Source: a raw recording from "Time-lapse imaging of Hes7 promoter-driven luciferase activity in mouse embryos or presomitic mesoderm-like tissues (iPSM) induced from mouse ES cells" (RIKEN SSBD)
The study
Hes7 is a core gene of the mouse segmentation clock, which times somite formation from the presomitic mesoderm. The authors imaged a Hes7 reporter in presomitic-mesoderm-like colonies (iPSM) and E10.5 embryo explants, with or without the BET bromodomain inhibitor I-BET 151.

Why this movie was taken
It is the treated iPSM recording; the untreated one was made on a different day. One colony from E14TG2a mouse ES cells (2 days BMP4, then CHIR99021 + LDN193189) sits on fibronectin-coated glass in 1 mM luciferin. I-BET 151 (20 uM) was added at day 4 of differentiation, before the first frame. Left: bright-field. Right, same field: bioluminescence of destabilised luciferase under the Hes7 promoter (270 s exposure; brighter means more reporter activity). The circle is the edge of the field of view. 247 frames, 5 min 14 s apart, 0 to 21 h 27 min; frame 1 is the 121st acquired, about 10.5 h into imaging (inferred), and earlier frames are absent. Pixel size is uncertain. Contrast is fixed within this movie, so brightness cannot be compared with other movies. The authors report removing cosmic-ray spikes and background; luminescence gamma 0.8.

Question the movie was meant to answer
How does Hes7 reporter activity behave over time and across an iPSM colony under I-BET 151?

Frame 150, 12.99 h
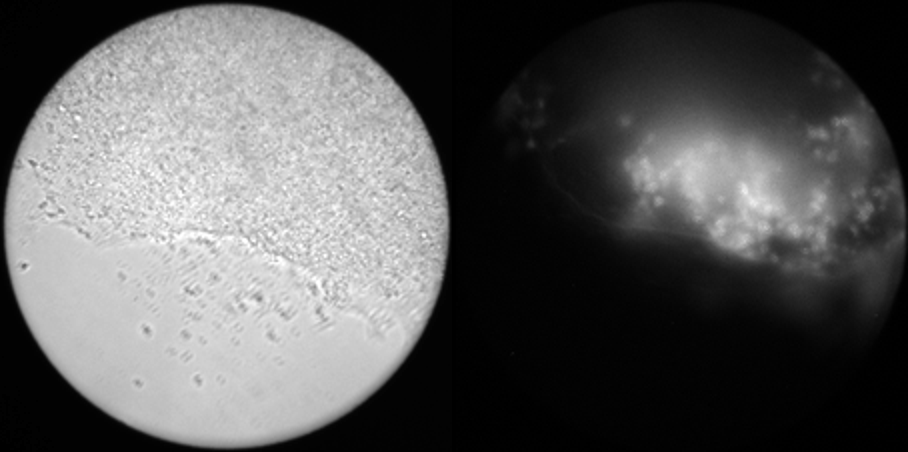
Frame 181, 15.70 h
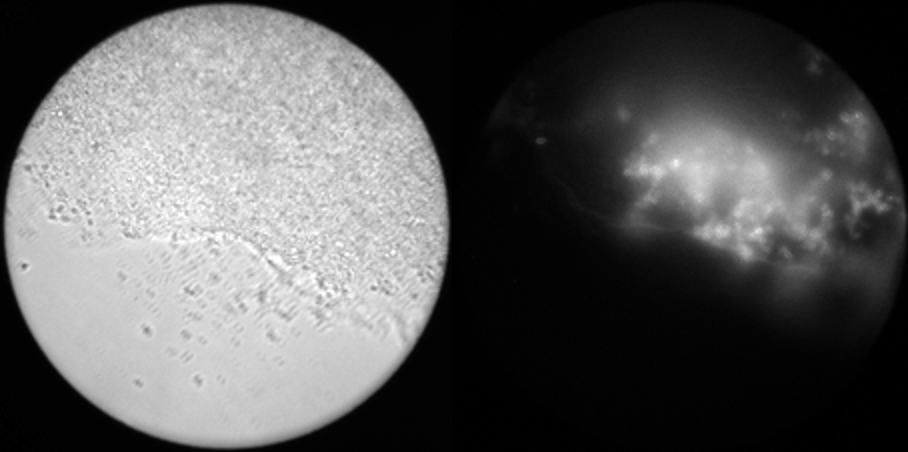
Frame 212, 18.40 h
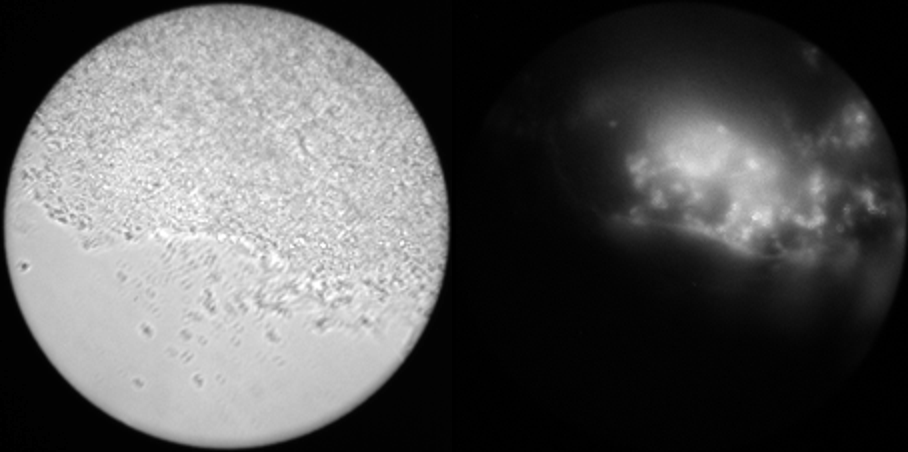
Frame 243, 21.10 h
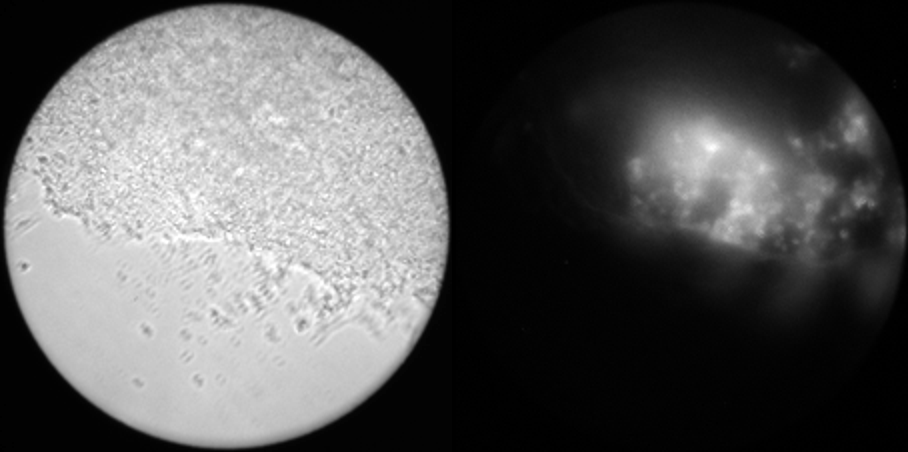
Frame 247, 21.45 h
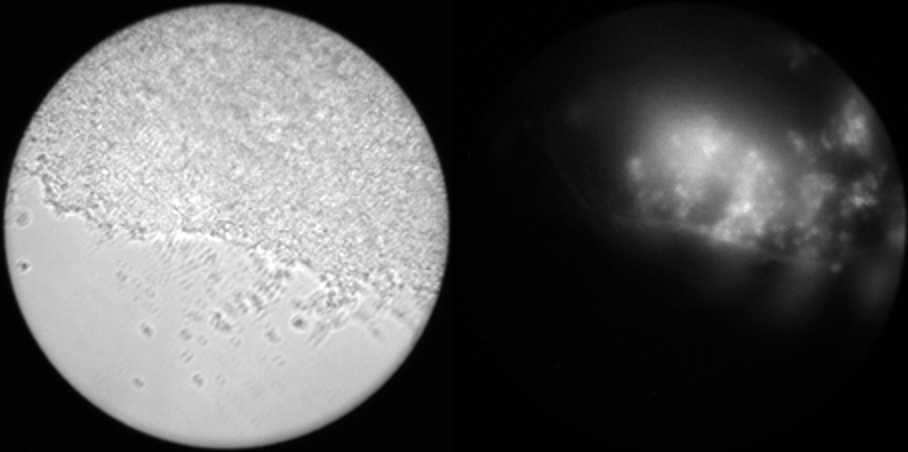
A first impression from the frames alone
A stationary low-Hes7 cleft appears near 14 h and recurs or persists at nearly the same place to the end. The notes describe a dim gap from about 17-18.4 h, but the close-ups already show a dim notch between two lobes at 14.0-15.9 h in nearly the same position, less distinct near 16.5-17.1 h and clear again from 18.3 to 21.45 h. That would give it a life of about 7 h, several clock cycles, and it lies roughly between the rhythmic right half and the non-rhythmic left half. It could be a lasting low state, a physical cleft or boundary between two cell populations, or thinned tissue. A barrier would explain why the halves do not share a beat.

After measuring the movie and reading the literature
A lasting dim notch in drug-treated clock tissue
In one of one drug-treated colony available, a small patch with less Hes7 reporter light forms at about 10-12 h, deepens and stays in nearly the same place to the end; no physical gap is visible, and whether its cells switched the gene down or simply became fewer was not tested.

Two limits come first. This is one notch in one of one treated colony available, and its cause cannot be tested here: there is no constitutive reporter, cell count or marker stain.

The dim notch itself is real. The bright deep focus has a darker finger between a left and a right lobe. Kymographs show one continuous stripe, a minimum tracker follows it for 9.8-10.5 h to the last frame, and a strict stripe criterion picks out this place and no other among 330 positions in frames 162-247. It starts at about 9.5-12 h, before the reader's 14 h, and is 29% deep at 14.6 h. It never fills: the lowest later depth is 16% against both shoulders, but only 7% against the left lobe alone. Near 16.5-17 h it is less distinct because the lobes dim. It persists and does not recur. It also shifts by several pixels, and it opens left into the lower-left dim zone, with a brighter rim below it.

The floor loses 27% of its light, the shoulders 16%. I favour a lasting local decline in Hes7 output within a fading, shrinking focus (about 55%). The source paper (PMC5869006) says untreated foci shrink as their periphery seems to differentiate. Fewer, thinner or defocused reporter cells remain a serious rival (about 33%).

A barrier is not supported. Bright-field shows no crack, though the same filter shows the colony edge. The lobes stay correlated, the right leading by 0.5-0.7 h, and late lag is larger above the notch in unbroken tissue. Against this, the phase difference appears only after the notch forms, correlation is near zero at some rows, the earlier lag above it has the opposite sign, scattered light inflates correlations, and the left rhythm does not beat noise (p=0.43; right p=0.013).

Could processing produce it? Drift, saturation and gamma do not. Widefield blur would fill a notch, not make one, but it sums light through depth, so depth or focus changes could contribute. The authors' background removal was not checked in raw data. The excerpt starts about 10.5 h into imaging, so earlier history is unseen; onset lies inside the movie.

The untreated movie has no narrow stationary notch by the strict test (0 matches in four windows), but its focus ends split by a broad lasting dark gap. Drug specificity cannot be judged from one against one. The paper passages read report blocked waves and no segments (n=2), and no notch; Fig 7J was not viewable. This is a minor detail of a known kind.

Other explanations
1. Fewer, thinner or out-of-focus reporter cells there, or bright cells gathering into lobes: about 33%. For: widefield luminescence; bright-field +3.5 grey levels at frame 241; the paper notes cells moving out of focus. Against: bright-field and luminescence do not correlate consistently in the deep region (r 0.00, 0.04, 0.18, 0.16, -0.13). Not excluded.
2. Physical cleft or boundary acting as a barrier between two clocks: about 7%. Against: no bright-field boundary; left and right stay correlated, r 0.67 at lag 0 before the notch, then 0.58 and 0.81 with the right leading by 0.5-0.7 h; correlation across the notch (median 0.16-0.35) is not below equal-spacing pairs elsewhere (median 0.15-0.23); late lag above the notch, in unbroken tissue, is larger (0.87 h, r 0.89).
For, or limiting: the phase difference does appear only after the notch forms; zero-lag correlation falls from 0.67 to 0.24; at rows y about 95-98 correlation across it is near 0; the lag above has the opposite sign at 9.6-15 h. Scattered light inflates correlations. Left rhythm does not beat AR1 noise (p=0.43; right 2.45 h, p=0.013), so part of the reader's 'non-rhythmic left half' survives.
3. Artefact: under 3%. See full report for projection and processing.
4. Recurrent clock trough at a fixed place: under 2%. The notch never fills and its floor trends down.

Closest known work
PMC5869006 (opened): nearest; same system and very probably the same movie. Same: foci shrink as the periphery seems to differentiate; Hes7 with I-BET 151 is non-wave and fluctuating. Left as new: only the place and time course of one stationary dim notch in one treated colony.
PMC12516320 (not opened, abstract only): Cdh2 knockout in iPSM with live Hes7 imaging; its abstract as shown mentions no such notch.
PMC10102234 (not opened, abstract only): zebrafish Ripply/Tbx6 ends clock expression at a somite boundary; analogous switch in embryos, with a boundary that is not seen here.

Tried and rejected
- Barrier test by equal-distance correlations: no overall deficit across the notch, but near 0 at y about 95-98.
- An apparent extra left-lobe cycle at 11-15 h (peaks 11.3, 12.8, 14.8 h against 11.7, 14.2 h on the right) was not pursued: the left rhythm is not distinguishable from AR1 noise.
- Bright-field crack: none, with the colony edge as positive control.
- 'Bay reaching the lower margin': rejected, a brighter rim lies below; the opening is to the left.
- 'Not specific to the drug', as claimed before: narrowed, because the strict stripe test found 0 matches in the untreated movie.
- Block-matching flow gave near-zero medians with no positive control; not used.
- A first motion script failed on a library argument; replaced in a check.

